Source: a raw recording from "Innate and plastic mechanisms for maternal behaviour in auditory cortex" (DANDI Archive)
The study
Isolated mouse pups emit ultrasonic distress calls, and virgin females can learn to retrieve pups while co-housed with a mother and litter. The authors imaged excitatory or inhibitory neurons in female auditory cortex during tones, pup calls and altered calls, to ask how much call sensitivity is innate and how experience and oxytocin shape it.

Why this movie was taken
It is a baseline recording from pup-naive virgin NV33 (C57BL/6), before co-housing; she was to be imaged again after first retrieval and after 5 days of co-housing. Pitch-shifted versions of a pup call were played (the session name suggests call 61f, listed as a prototype); sound times are not stored. One grey panel shows a calcium indicator (type not recorded) in inhibitory neurons; a cell brightens as calcium rises with firing. The clip covers 0-58.62 s, 230 frames about 0.26 s apart, from raw frames 478-711 of 980. A 5-frame (1.3 s) running mean and slight smoothing blur fast events; flickering grain is photon noise. Contrast is fixed; motion and bleaching are uncorrected. Scale not recorded; the picture may be rotated or mirrored.

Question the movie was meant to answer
Does calcium in individual inhibitory neurons of a pup-naive female change while pitch-shifted pup calls are played, and if so in which cells and when?

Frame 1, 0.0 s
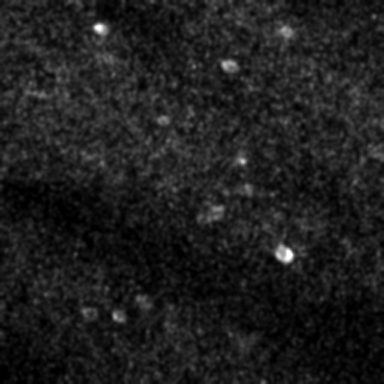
Sparse inhibitory interneurons in the auditory cortex of a female who has never cared for pups carry the calcium indicator here. Such cells are a minority of cortical neurons. In general, they receive thalamic and local excitatory input and release GABA onto neighbours, shaping how strongly and how selectively excitatory cells respond to sound. When one fires, calcium enters through voltage-gated channels and the indicator brightens, then fades over a second or so as calcium is cleared. Pitch-shifted pup calls test how widely these cells are tuned around the natural call before maternal experience; sound times are missing, so a transient cannot be tied to a particular call.

About ten cell bodies stand out from a dim felt of labelled processes and out-of-focus cells. Several, including the lower-left pair, look like rings, as expected if the indicator fills cytoplasm but is kept out of the nucleus. Two somata are much brighter than the rest, but one frame cannot separate firing from high resting calcium or strong expression. The darker bands are probably shadows of overlying blood vessels. In the close-up, one faint soma and a short streak, possibly a dendrite, rise above the neuropil, with no clearly active cell. This is a mid-session reference, not a guaranteed silent baseline.

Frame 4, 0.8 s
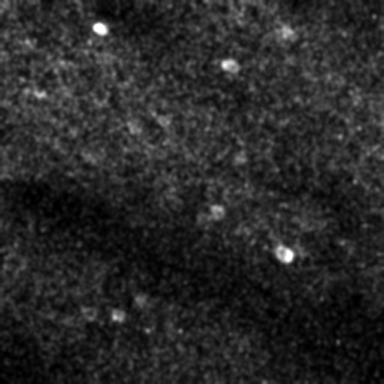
Calcium is rising in part of the inhibitory network, most clearly in the brightest upper-left interneuron, whose soma climbs over the interval to a solid, strong signal. That change fits a burst of spikes opening its calcium channels. The diffuse felt of labelled processes around it brightens by about 40%, mainly in the upper half of the tissue. The short streak, possibly a dendrite, becomes stronger and a faint soma emerges nearby. Many inhibitory processes are therefore probably receiving a shared drive, whether a call reaching cortex through the thalamus or a spontaneous shift in arousal.

Other cells are starting to join: the upper-middle cell, the central ring and the brighter of the lower-left pair each gain roughly a third or more. The bright neuron below centre and the dimmer lower-left cell hold nearly steady, which argues against a general change in illumination. The small soma near the centre fades instead, through falling calcium or a slight focal shift; such a shift could also explain the emerging faint soma. Because of the running mean, the true onset may be sharper than this ramp.

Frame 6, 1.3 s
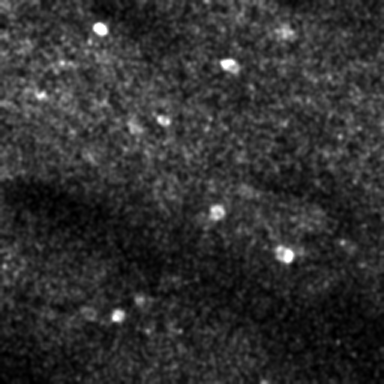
Activity is now spreading to more inhibitory interneurons, with calcium climbing together in at least four scattered somata. The soma between the upper-left cell and the centre stands out most, going from barely above the neuropil to distinct. The upper-middle cell, the ring-shaped cell near the centre and the brighter of the lower-left pair also rise steadily, the last two nearly doubling, as expected if each is firing. The surrounding felt of processes keeps brightening as well, reaching about 1.7 times its level at the start, so somata and processes share this wave.

Shared excitatory input, from a call or from spontaneous cortical activity, probably recruits these cells, but not uniformly: the lower-left partner and the diffuse upper-right soma gain little. The upper-left cell stays near display saturation, so a further rise there would be hidden. The running mean blurs true onsets, although the felt and the upper-left cell began to rise before these somata. A small focal shift may contribute, since the central cell's ring sharpens, but it would less easily explain brightening in so many separate cells.

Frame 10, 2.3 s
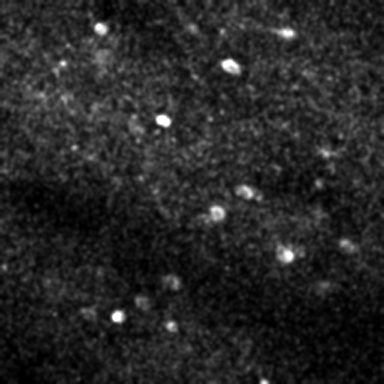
The imaged plane has probably begun to move slightly in depth, so the newest somata cannot be read simply as more inhibitory neurons firing. Several somata just above and to the right of the central ring-shaped cell, near the right edge and around the lower-left pair go from nearly invisible to distinct, mostly from about 1.5 s onward. The diffuse upper-right cell sharpens into a compact soma with a thin process, probably a dendrite. Meanwhile the bright cell below centre loses part of its outline and the tissue shifts slightly sideways. Brain movement as the mouse shifts posture could do this, though delayed firing in some of these cells is also possible.

Real activity is probably present too. The cells recruited by 1.3 s rose before these somata appeared: the central ring and the brighter lower-left cell peak near 1.8 s at about three times their starting signal, and the soma between the upper-left cell and the centre climbs to saturation. The upper-left cell, the short streak at left and the surrounding processes dim, as expected if the earlier drive is ending.

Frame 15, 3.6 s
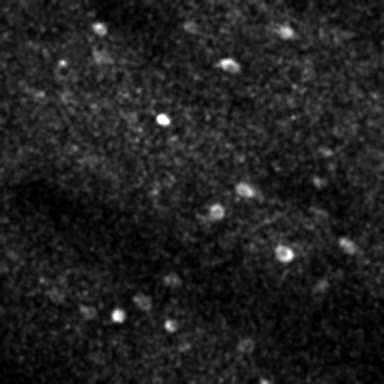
Calcium is probably subsiding in part of the inhibitory network. The upper-left interneuron keeps losing signal, mostly before about 3 s, and the felt of processes around it thins gradually, as expected if the shared drive has ended and pumps are clearing calcium. No new soma shows a clear transient. The soma between the upper-left cell and the centre stays saturated, so it has not followed this decline far enough to show, either because it is still firing or because its excess signal is hidden.

The tissue is still moving slightly: many somata shift a little in the same direction. The neuron below centre regains its full ring, while the upper-right soma loses its thin process and blurs, which suggests partial return toward the earlier plane. However, most somata that emerged by 2.3 s remain, and another faint one appears near the bottom, so recovery is incomplete. The dimming of the upper-middle cell's lower half therefore cannot be assigned to calcium alone.

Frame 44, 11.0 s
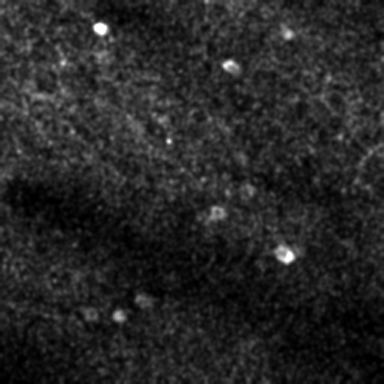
A second wave of activity is probably recruiting the upper-left interneuron and the inhibitory processes in the upper half of the tissue. That soma stays dim until about 7 s, recovers slightly, then jumps to saturation between 10.5 and 11 s as the felt brightens. The same pairing occurred at 0.8 s, so this cell may share the processes' excitatory drive, from a call or from arousal. The upper-middle cell and the ring below centre do not brighten with it, arguing against a general illumination change; the brighter lower-left cell gains modestly.

Before this, the soma between the upper-left cell and the centre probably clears its calcium: it leaves saturation gradually and loses more than half its signal by 6.7 s, while the somata at the right edge and above the central ring are still near their 3.6 s level. Those two, with the one toward the bottom, then fade together until about 8.5 s, as the plane probably drifts back in depth. A curved outline newly visible at the right edge suggests some displacement remains, possibly adding to the new brightening.

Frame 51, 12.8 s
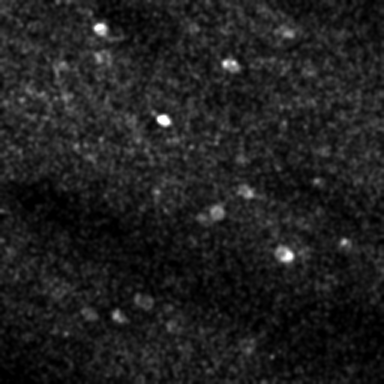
The wave in the inhibitory processes peaks and passes, and the tissue then shifts in depth again. The felt and a few streaks and bright points within it, probably dendrites, strengthen until about 11.5-11.8 s, then fade together. The upper-left interneuron loses some signal by the end. Calcium clearance probably contributes, but movement of the plane now overlaps it.

The soma between the upper-left cell and the centre appears faintly at 11.3 s, while the curved outline at the right edge and the point beside the soma are still present, then saturates by 12.3 s. Only around then do those structures vanish and the somata near the right edge and above the central ring return, while the ring fills in, as if cut away from its nucleus. This early start suggests that the cell is firing and that better focus only adds to its later rise. The 0.8-2.3 s order, processes before displacement, recurs, perhaps because arousal or a sound leads the mouse to move.

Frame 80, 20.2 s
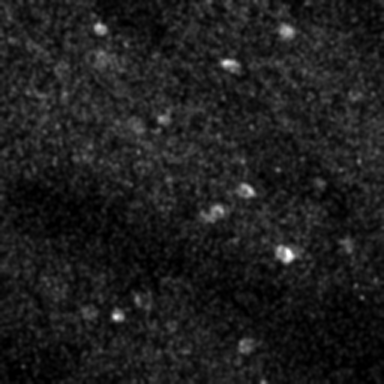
The inhibitory neuron between the upper-left cell and the centre is probably clearing the calcium left by a burst of firing. Its soma falls from saturation at 12.8 s to moderate by 15.4 s and faint by about 19 s. Over the first 3-4 s of that fall, the somata near the right edge, around the lower-left pair and above the central ring remain visible, so loss of focus alone explains it poorly. This supports real firing as part of its earlier climb, and the slow fall may mean that spiking tapered off instead of stopping at once.

No new wave crosses the upper processes, but those in the lower half brighten by about a quarter between 17.7 and 19.2 s and then fade. The upper-middle and brighter lower-left cells rise with them, which may be a local, spontaneous event outside the earlier rhythm. Slight drift in depth probably contributes: a bottom soma emerges, the cell below centre strengthens too, and by 20.2 s the central ring and the cell above it show darker nuclei while the right-edge soma blurs. Activity and refocusing cannot be separated here.

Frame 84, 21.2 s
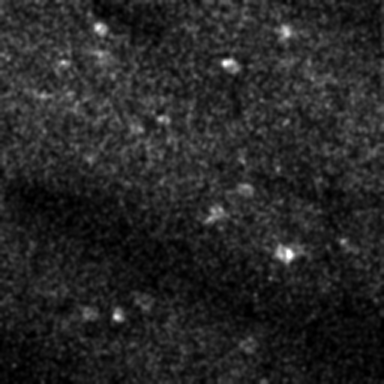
A third wave of input is probably reaching the inhibitory processes in the upper half of the tissue, while the imaged plane again moves in depth. The felt brightens mainly after 20.7 s, along with the short streak at left, and a small bright point sharpens on a faint soma near it. The bright neuron below centre and the lower-left pair do not rise in step, arguing against an illumination change. The upper-left interneuron gains only slightly, so its pairing with the felt is weaker this time.

Displacement is clear too: the soma above the central ring fades steadily from about 20.5 s, the bottom soma dims, and the right-edge soma shrinks to a point with a thin streak. Part of the brightening in small structures may therefore be refocusing. Because this drift seems to begin before the felt rises, it weakens my suggestion at 12.8 s that activity precedes movement, although the running mean blurs the order.

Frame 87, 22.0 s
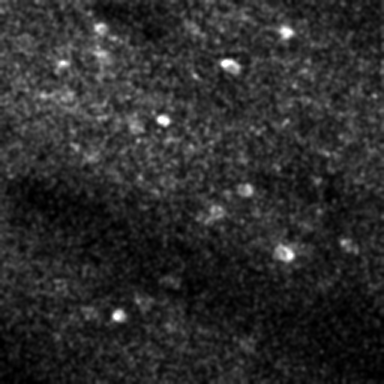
The inhibitory neuron between the upper-left cell and the centre is probably firing again: its soma climbs steadily from moderate to saturated within 0.8 s, while the faint soma beside it gains only slightly. The upper-right soma, the upper-middle cell and the brighter of the lower-left pair also rise, but the upper-left interneuron does not, so recruitment is selective.

The plane is still moving. The right-edge soma and the one above the central ring return, the lower-left partner and bottom soma fade, and the neuron below centre shows a clearer nucleus. Refocusing may therefore explain some of the brightening.

This is the third time this neuron has saturated soon after the surrounding processes brightened, at about 2, 12 and 22 s. That roughly ten-second spacing would suit a regularly repeated sound, with movement as part of the mouse's reaction, but three events and missing sound times cannot establish it.

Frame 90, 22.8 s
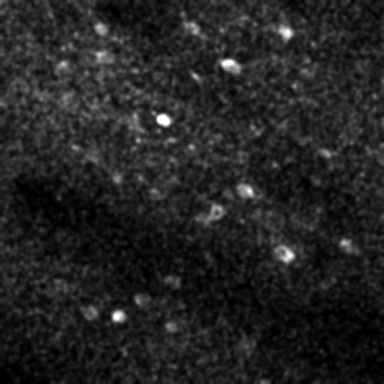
The third wave in the inhibitory processes is probably ending: the felt across the upper half thins steadily through the interval, as expected when input stops and pumps clear calcium. The upper-left interneuron dims modestly. The small bright point near it fades, leaving a faint ring-shaped soma. The neuron between the upper-left cell and the centre moves the opposite way, with more of its soma saturating, so it still gains calcium while the felt declines. Its firing may outlast the shared drive, or the indicator may simply lag. The brighter lower-left cell and the upper-middle cell stay near their raised level.

The plane is still moving in depth, which probably explains many of the new somata, although delayed firing in some is possible. The central ring gains a sharp, dark nucleus, the lower-left partner and its neighbours become distinct, and compact somata emerge toward the bottom and along the vessel shadow. The cell above the central ring brightens too, through refocusing, calcium or both. Much the same group appeared near 2.3 and 12.8 s, so the brain probably repeats a similar displacement after each wave. Movement may also remove some of the felt's signal.

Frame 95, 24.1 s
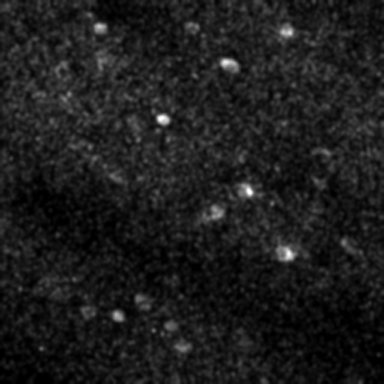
The third wave is probably dying away, and calcium is now starting to clear from the neuron between the upper-left cell and the centre. The felt of inhibitory processes keeps thinning, steadily, while that neuron's soma stays saturated until about 23.6 s and then shrinks and dims slightly. Its decline thus becomes visible after the felt's, as expected if its firing outlasted the shared drive, although saturation hides when calcium really peaked. The brighter lower-left cell loses about half its signal and the upper-middle cell dims too, probably ending transients of their own, but the cell above the central ring holds its signal, arguing against a uniform loss of light.

The plane is still drifting in depth, so not all dimming is clearance. The right-edge soma narrows to a thin process, the compact soma along the vessel shadow gives way to a faint streak, and the central ring loses its sharp nucleus. Meanwhile a bottom soma emerges from about 23.3 s and persists. No cell shows a convincing new burst.

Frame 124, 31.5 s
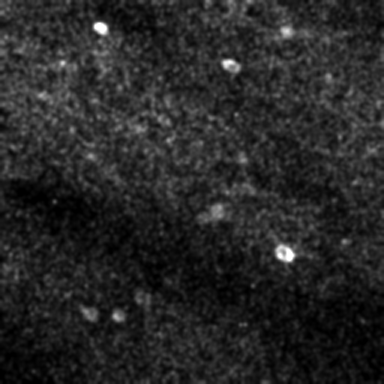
A fourth wave of drive is probably reaching the inhibitory processes: their felt stays dim until about 30.2 s, then brightens by 31.5 s, mostly across the upper half, with the upper-left interneuron reaching saturation. Earlier waves came near 0.8, 11 and 21 s, so this one strengthens the roughly ten-second rhythm and favours a repeated sound, though a regular internal rhythm or movement remains possible. The upper-left cell's pairing with the felt returns, although its soma had been recovering gradually since about 26.6 s.

Before this, the neuron between the upper-left cell and the centre falls from near saturation to faint by 25.3 s, while the somata above the central ring and at the right edge persist. Calcium clearance therefore probably dominates, faster than after 12.8 s, perhaps because firing stopped more abruptly. It has not yet risen with this wave.

From about 28.9 s those other somata fade and the neuron below centre sharpens into a ring, so the plane is drifting back and may add to the brightening.

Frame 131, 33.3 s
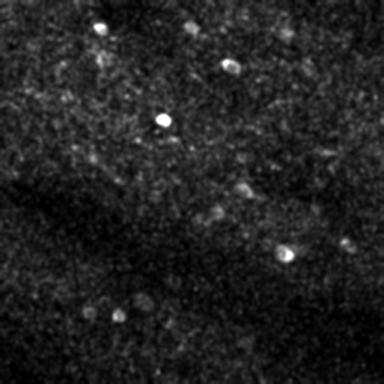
The neuron between the upper-left cell and the centre is probably firing for the fourth time, just after the surrounding processes were driven. Its soma is barely visible at 31.7 s, distinct by 32.0 s and saturated by 32.8 s; because of the running mean, this one-second ramp could hide a much more abrupt onset. The felt peaks around 31.7-32.3 s, along with a bright point and fine streaks at left, probably dendrites, then fades. The upper-middle cell and the brighter of the lower-left pair also gain up to about 32.3 s, so the wave recruits them too, though less strongly.

The neuron's rise begins while the dimmer lower-left cell and the ring below centre still look unchanged. Only from about 32.8 s do the cell above the central ring, the right-edge soma and one near the top emerge, as the lower-left partner fades and the ring becomes lopsided. This favours activity before displacement, against my doubt at 21.2 s, although refocusing may boost the later rise. Recurrence near 2, 12, 22 and 32 s strengthens the case for a regularly timed input, perhaps a sound to which the mouse also moves.

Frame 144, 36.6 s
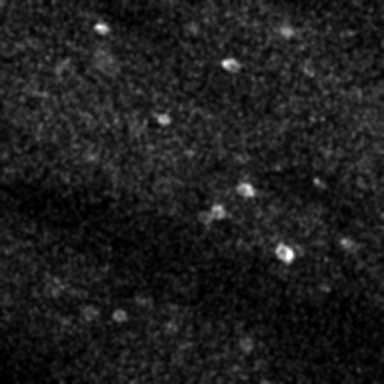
The neuron between the upper-left cell and the centre is probably clearing calcium after its fourth burst, after most of the shared drive has ended. The felt of inhibitory processes and the bright points and fine streaks around this soma fade mostly by about 33.5 s, leaving a weak remainder, roughly a fifth of the wave, until about 35.3 s. The soma stays saturated through this time, shrinks by 35.6 s and drops quickly to a moderate signal by 36.6 s. The cell above the central ring is brighter than before, so loss of focus alone explains this fall poorly. The same sequence followed the third wave, which supports firing that outlasts the main input, although weak residual drive, a slowly recovering indicator or a hidden peak could also prolong it.

Some drift in depth continues: the soma near the top fades, the central ring and the cell below centre show darker nuclei, and a bottom soma emerges. The upper-left interneuron dims until about 34.8 s, then partly recovers without any rise in the felt, so this looks more like refocusing or its own activity than a new wave.

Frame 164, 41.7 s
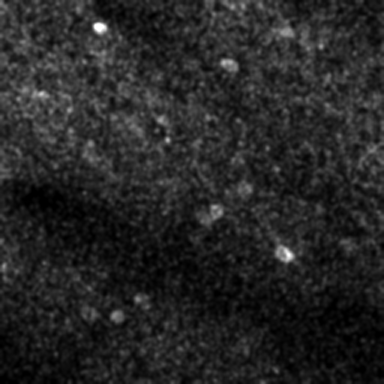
A fifth wave of drive is probably reaching the inhibitory processes, about ten seconds after the fourth. Their felt stays dim until about 41.0 s, then brightens by 41.7 s, most strongly across the upper half, while the upper-left interneuron jumps to saturation. The upper-middle cell, the neuron below centre and the lower-left pair do not rise with them, so a general illumination change remains unlikely. Five waves at nearly equal spacing make chance spontaneous activity a poor explanation and favour a regularly repeated sound, though without sound times a timed movement or internal rhythm is still possible.

Before this, the neuron between the upper-left cell and the centre fades slowly from moderate to faint and has not yet joined the wave. Clearance probably contributes, but so does drift in depth: the cell above the central ring dims gradually, the right-edge soma fades late, and a soma beside the lower-left pair emerges. The curved outline at the right edge and a bright point beside the faded neuron also reappear, so refocusing may add to the brightening.

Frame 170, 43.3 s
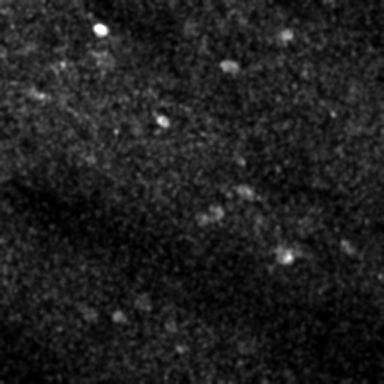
The fifth wave in the inhibitory processes peaks and passes, and the neuron between the upper-left cell and the centre probably fires after it once more, but weakly. The felt and the short streak at left strengthen until about 42.2-42.5 s, then the felt thins quickly. That neuron's soma starts to rise at about 42.5 s, as the felt peaks, and by 43.3 s reaches only about half the brightness of its earlier bursts, without saturating. The upper-left interneuron stays saturated while the felt falls, so its calcium may outlast the shared drive.

Displacement is harder to separate this time, and the tissue jumps sideways near 43.3 s more than after any earlier wave. The cell above the central ring broadens and the right-edge soma emerges from about 42.2-42.7 s. The bright point beside the neuron and the curved outline then vanish, fine processes sharpen, and the neuron below centre turns lopsided. This wave therefore repeats the timing near 2, 12, 22 and 32 s, but adds little to my 33.3 s argument that activity comes first: displacement may explain much of this soma's rise, or hide part of a stronger one.

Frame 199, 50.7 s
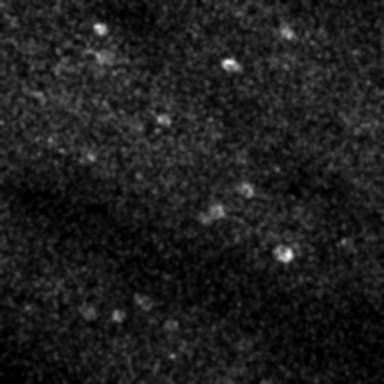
The fifth wave is over, and the neuron between the upper-left cell and the centre is probably clearing calcium after a weaker burst. Its soma has already lost much of its signal by 44.5 s, whereas after the third and fourth waves it stayed saturated for about two to three seconds after the felt peaked. The cell above the central ring persists, so loss of focus alone explains the fall poorly, though a thin process visible beside the soma suggests the plane has shifted too. The upper-left interneuron also leaves saturation by 44.5 s, so its calcium outlasts the felt only briefly.

The same neuron then brightens again modestly between about 46 and 48.6 s, and ends dimmer. The upper-middle cell rises over the same time and stays bright, while the felt gains only slightly. This could be spontaneous firing in a few cells between waves, but the neuron below centre strengthens around 48.1 s and the right-edge soma fades later, so refocusing is equally possible. No sixth wave is visible yet, which still fits ten-second spacing.

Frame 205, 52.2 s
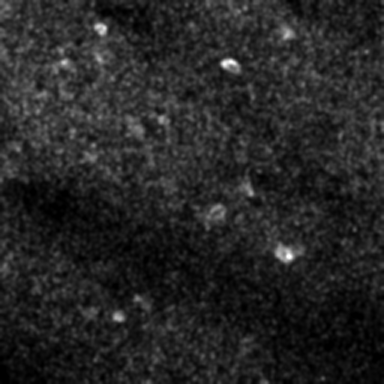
A sixth wave of drive is probably reaching the inhibitory processes, about ten seconds after the fifth, as the spacing predicted. Their felt stays dim until about 51.5 s, then brightens progressively to 52.2 s, mostly across the upper-left tissue, while the vessel shadow stays dark. This further supports a regularly timed input, such as a repeated call. The upper-left interneuron rises only modestly, so its coupling to the felt varies between waves. The neuron between it and the centre remains moderate and even shrinks slightly; it has not yet fired with this wave.

The plane is moving too. The bottom soma and the right-edge soma fade before the felt clearly rises, then the central ring gains a dark nucleus as its neighbour disappears, and the cell above it narrows to a thin process. The point emerging near the upper-left cell and the soma strengthening beside the neuron may therefore be refocusing. Here movement seems to start no later than activity, so the order argued at 33.3 s is not consistent.

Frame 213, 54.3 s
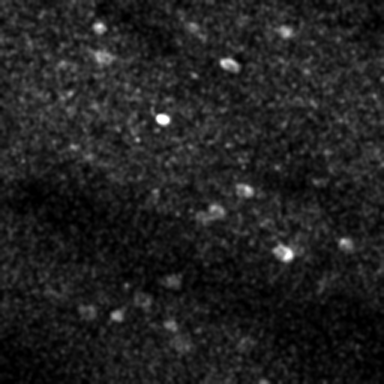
The neuron between the upper-left cell and the centre is probably firing for the sixth time. Its soma gains slightly by 52.5 s, reaches near saturation by 53.0 s and stays there to 54.3 s, while the felt holds until about 53.0 s and then thins steadily. The lag behind the processes and the outlasting signal both repeat, so this cell is the most consistent candidate for a response to a regularly timed input near every ten seconds.

A second cell probably fires too: the faint soma below the upper-left cell more than doubles its signal between 52.2 and 53.5 s, then falls most of the way back by 54.3 s, opening from a bright point into a faint ring-like outline. A change of depth probably shapes part of this. The plane moves mostly afterwards: at 53.0 s the right-edge soma is only a hint and the cell above the central ring is still diffuse; both become distinct by about 54.0 s, along with several lower somata. Much of the neuron's rise therefore precedes the clearest refocusing, which favours real firing, although its faint neighbour fading during the rise shows some movement had begun. The upper-left interneuron itself shows no burst.

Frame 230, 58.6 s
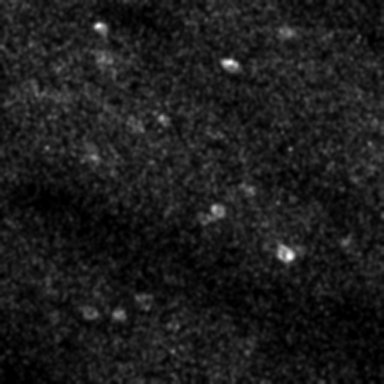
The neuron between the upper-left cell and the centre is probably clearing calcium after its sixth burst, but this fall cannot be cleanly separated from drift in depth. Its soma stays saturated until about 55.0 s, some two seconds after the felt began to thin, then falls steeply to moderate by 55.8 s and more slowly to faint by 58.6 s. The cell above the central ring and the right-edge soma begin to fade at the same time, from about 55.0 s, although both are still visible at 55.8 s. The neuron loses a larger share of its signal, so clearance probably contributes to the steep phase. Later the central ring gains a dark nucleus and the neuron's faint neighbour returns, so drift probably adds to the slow tail.

The felt stays dim and no seventh wave appears, which still fits ten-second spacing. This cell therefore remains the best candidate for a repeated response in this pup-naive female. If pitch-shifted calls drove the waves, it would be broadly tuned across them, but without sound times or motion correction neither that nor a movement-related signal can be settled.

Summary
Cortical inhibitory neurons receive thalamic and local excitatory input and release GABA onto neighbours. Spiking admits calcium, which brightens the indicator until it is cleared. Here, a felt of labelled processes, strongest in the upper half of the tissue, brightened near 0.8, 11, 21, 31.5, 42 and 52 s, spaced 10.0-10.4 s apart. A shared, regularly timed drive is the likeliest cause. The upper-left interneuron rose strongly with four waves but only slightly near 21 and 52 s. The neuron between it and the centre rose after each wave, saturating near 2, 12, 22, 33 and 53 s but reaching only about half that level near 43 s. In most cycles its signal outlasted the felt, then fell over seconds. The upper-middle and brighter lower-left cells joined mainly the first and third waves, and less the fourth; the central ring rose clearly only in the first. The neuron below centre showed no consistent rise, arguing against an illumination change. The imaged plane also moved in depth around most waves, making other somata appear and vanish together, so some of the apparent activity is probably refocusing.

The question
Partly. Calcium probably changes in at least two inhibitory neurons of this pup-naive female, and probably in two or three more. The upper-left cell is saturated with the felt at 11.0 and 41.7 s but dim at 22.8 s. The neuron between it and the centre is faint at 11.0 and 41.7 s, saturated at 22.8 s and weak again at 58.6 s. The second cell is the stronger candidate: near 33 and 53 s its rise began before most other somata came into focus, and its falls near 6 and 25 s occurred while they remained visible. The rhythm is probably set by the experiment: in three other pitch-shift recordings, one from this female and two from another, the tissue tends to brighten at the same point of a 40-frame (10.2 s) cycle counted from the start of recording. That favours a repeated sound over an internal rhythm, but without sound times or motion correction, call-evoked activity and pitch preference cannot be established.

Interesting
1. In its strong waves the upper-left neuron rises with the felt, within about 0.2 s; the other follows the felt by 0.6-1.3 s. They may be different inhibitory types or receive direct versus recurrent input. Moderate confidence in the order, low in the cause. Test with unsmoothed, motion-corrected traces, a calcium-independent second marker and subtype labelling.

2. Different waves recruited different cells: the upper-left neuron was weak in waves three and six, while the upper-middle and lower-left cells were strong in waves one and three. In another pitch-shift recording of the same field, the upper-left neuron again rose strongly near only four of six expected times. Cells might prefer certain pitch shifts, but state changes or depth could explain this. Low confidence, from few events. Test by aligning responses to the stimulus log over all 980 frames, with many repeats per call.

3. Similar displacement recurs around the waves, so the mouse may move or become aroused in time with the input; tones alone can trigger whisking in mice (PMC13326863). Fairly confident in the repeated displacement; its cause is a guess. The somata at the right edge and above the central ring emerged after the felt rose in all six waves, but slower drift preceded some, and a few of these somata may be firing late. Test with body and pupil video and silent trials. Volumetric imaging would show whether the felt itself brightens or simply comes into focus.

